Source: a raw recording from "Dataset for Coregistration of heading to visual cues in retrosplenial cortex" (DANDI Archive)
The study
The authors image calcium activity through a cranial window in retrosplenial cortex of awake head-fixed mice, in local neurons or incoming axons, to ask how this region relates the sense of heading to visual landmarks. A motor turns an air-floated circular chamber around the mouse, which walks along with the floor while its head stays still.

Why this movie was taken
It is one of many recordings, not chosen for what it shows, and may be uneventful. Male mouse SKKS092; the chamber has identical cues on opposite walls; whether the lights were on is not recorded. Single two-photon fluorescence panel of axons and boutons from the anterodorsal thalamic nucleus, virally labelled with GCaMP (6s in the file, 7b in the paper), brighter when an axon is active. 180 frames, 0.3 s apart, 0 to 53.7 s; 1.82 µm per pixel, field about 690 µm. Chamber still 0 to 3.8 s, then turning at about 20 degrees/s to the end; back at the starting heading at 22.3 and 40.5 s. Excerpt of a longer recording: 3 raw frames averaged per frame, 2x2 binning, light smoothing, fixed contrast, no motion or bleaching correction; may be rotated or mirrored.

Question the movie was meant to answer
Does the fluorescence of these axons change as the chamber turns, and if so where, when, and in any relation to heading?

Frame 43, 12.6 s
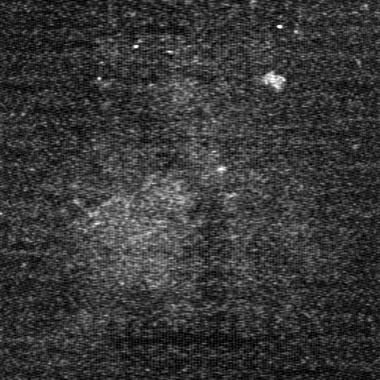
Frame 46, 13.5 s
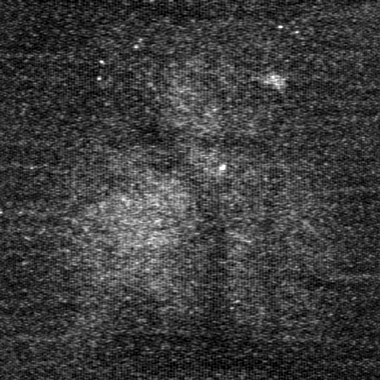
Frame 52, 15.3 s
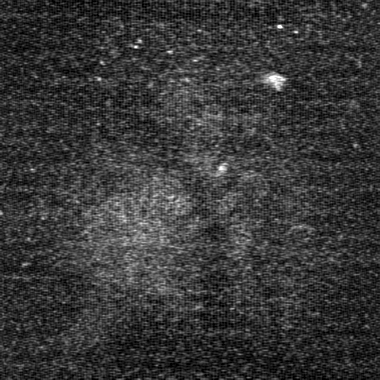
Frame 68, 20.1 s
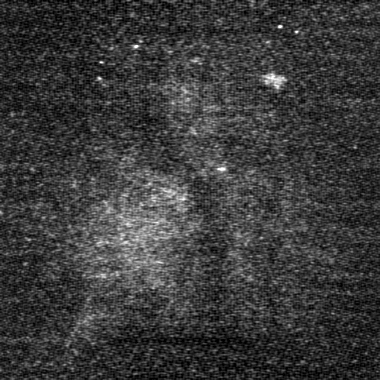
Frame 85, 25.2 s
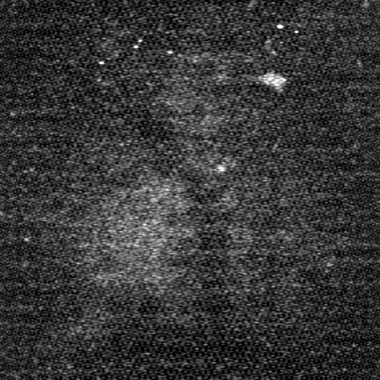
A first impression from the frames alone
The same branched axon fires on two successive turns near 150-175 degrees, not at the opposite identical wall. Frames: the strands peak at about 11.7 s and plateau at 30.0-30.9 s, at headings within roughly 10-15 degrees of each other, while the compact patch and puncta stay steady. They are dark near 21 and 39 s, on the passes facing the matching wall. Knowledge: many anterodorsal axons are head-direction tuned. Inference: this is the best single-axon candidate for a heading signal that resolves an ambiguous cue pair although the head never rotates. It is only two of three passes.

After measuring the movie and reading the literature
Thalamic axon flashes twice, a turn apart
One branched thalamic nerve fibre brightened at nearly the same heading on two of three turns of the chamber but stayed dark on the third, which is compatible with the published heading signal but too little to show that this fibre carries it.

Axons from the anterodorsal thalamus carry head-direction signals to retrosplenial cortex. Here the head is still while a chamber with identical opposite walls turns around it. The first reader saw one branched strand light on two successive turns and not at the opposite heading.

The test that the claim needs, heading tuning over many turns with a shuffle and known lighting, cannot be run on this excerpt. The small version that can be run is not significant by circular shift (p = 0.14); random placement of two events gives p = 0.023, without correction for choosing the strand by eye.

What is seen is real: 1 arbor, 2 of 3 same-heading passes, 0 of 2 opposite passes. The arbor brightens at about 11-14 s and 30-32 s. Masks from each event overlap ninefold above chance, and each recovers the other event at more than 10 robust SD. Measured in-plane shift is zero during both. The best lag is 18.6 s, a rotation of 370 degrees. Averaging and binning could blur timing or hide faint events, but would not draw the same branches twice. The short excerpt could, however, produce the heading match by chance.

One detail was wrong. Recorded headings at the peaks are 54 and 64 degrees, not 150-175; the reader's figures fit rotation from the starting heading.

Several measurements go against tuning. The third pass is silent (1.0 +/- 0.9 grey levels against about 70), although landmarks and the texture beside the strand indicate no gross focus change. Nothing comparable occurs from 33 s to the end, more than a full turn. None of five other strands or patches traced recurs at its own heading. Across five axon movies only 3 of 41 within-ROI event pairs share a heading, 7% against a 13% null. Those ROIs were chosen for rare events over under three turns, so this is weak evidence. A weak positive correlation of the third pass with the others (r = 0.49 and 0.43) leaves a faint response possible.

An unreliable head-direction axon (about 45%, resting largely on the paper) and a coincidence of sparse bursts (about 45%) cannot be separated here. A landmark response is disfavoured because it should appear twice per turn. That this axon resolves the two walls, and why it skipped a turn, are untested.

The nearest known result is the source paper itself, which reports unimodal ADN axons with symmetric cues in light, maintained for several trials in darkness, and bimodal visual-cortical axons. The proposed finding is at most one example of it. Only the skipped turn is left over; lowered network gain without cues is known in ADN, but the light state is unrecorded. The full 7,550-frame recording with its light log would settle it.

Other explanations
1) Sparse, untuned or state-driven bursts that happened to fall one turn apart (about 45%, not distinguishable from the best account here). For: third pass silent; circular shift p = 0.14; other strands do not recur; strand chosen from many. Against: tight lag, near-equal amplitude.
2) Heading tuned but intermittent through network gain or anchoring (about 10%, counted inside the 45% above). For: ADN gain falls and drift rises without cues. Against: a modest drift would move the event, but after 33 s nothing exceeds 3.2 SD (frame 118) over more than a full turn. Untested: light state.
3) Visual landmark response (about 5%): should appear twice per turn; both opposite passes are dark.
4) Motion, focus, display or excerpting artefact as the cause of the two flashes (under 3%): branch-shaped, zero shift, ring steady, two independent masks. Averaging 3 raw frames, 2x2 binning and light smoothing can blur timing by about 0.3 s and hide faint events, but cannot create one branch pattern in about 10 consecutive frames twice. Single-plane imaging could merge several crossing axons into 'one' arbor, and a micrometre-scale focus change could hide a thin axon on pass 3; neither is excluded. The excerpt (540 of 7,550 raw frames) could by itself produce the apparent heading match.

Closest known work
Nearest: PMC10082791 (opened), same dataset; reports unimodal ADN axon tuning with identical opposite cues in head-fixed mice, i.e. the proposed claim, over many turns and axons. Here: one arbor, two of three passes. Left as new: only that this arbor was silent on one full turn, which is unexplained and may be mere unreliability.
PMC10060160 (opened): in freely moving mice ADN populations drift and network gain falls when cues are removed; a possible reason for unreliability, not this test.
PMC9770022 (opened): rat ADN cells under disorienting rotation keep firing but lose directionality, and rates fall with rotation speed and darkness; the head is physically rotated there.
PMC9761682 (opened): RSC cells become bidirectional in twofold-symmetric spaces while classic HD cells stay unidirectional; rat RSC cells, not thalamic axons.
PMC10932540 (opened, searched passages only): ADN and RSC head-direction codes nearly synchronous (abstract); no symmetric-cue passage found.

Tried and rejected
Whole-frame pattern correlation against heading lag: dominated by slow changes, no clear 180 or 360 degree peak in the axon movies, uninformative. ICA of the main movie: mostly noise traces, component maps rendered blank, discarded. Automated transient ROIs: recovered a visible repeating ROI (1 of 6 in this movie had two threshold events, at the same heading), so the detector sees the known case; in the other movies 31-44 ROIs each, mean 360-degree autocorrelation near zero. Pooled axon pairs, including this movie's one: same heading 3 of 41 (7%, null 13%), opposite heading 15% (null 14%).
Heading-binned images suggested by eye a lower-left strand on passes 1 and 2; measured, it has only one event above 3 SD (21.0 s), so that recurrence is not confirmed. Of five other strands or patches traced, none recurs at the same heading; the upper-right one has events at -73 and 76 degrees, and a left strand drawn from the last frames also peaks at 51 degrees on pass 2, unlike its own late heading.
Cutting the other way: the rectified pass-3 tuning curve correlates weakly with passes 1 and 2 (r = 0.49 and 0.43), though no pass-3 event is detectable; a faint response is not excluded. Image corners brighten slightly after turning starts (41.7 to 44.0), not diagnostic of the lights.

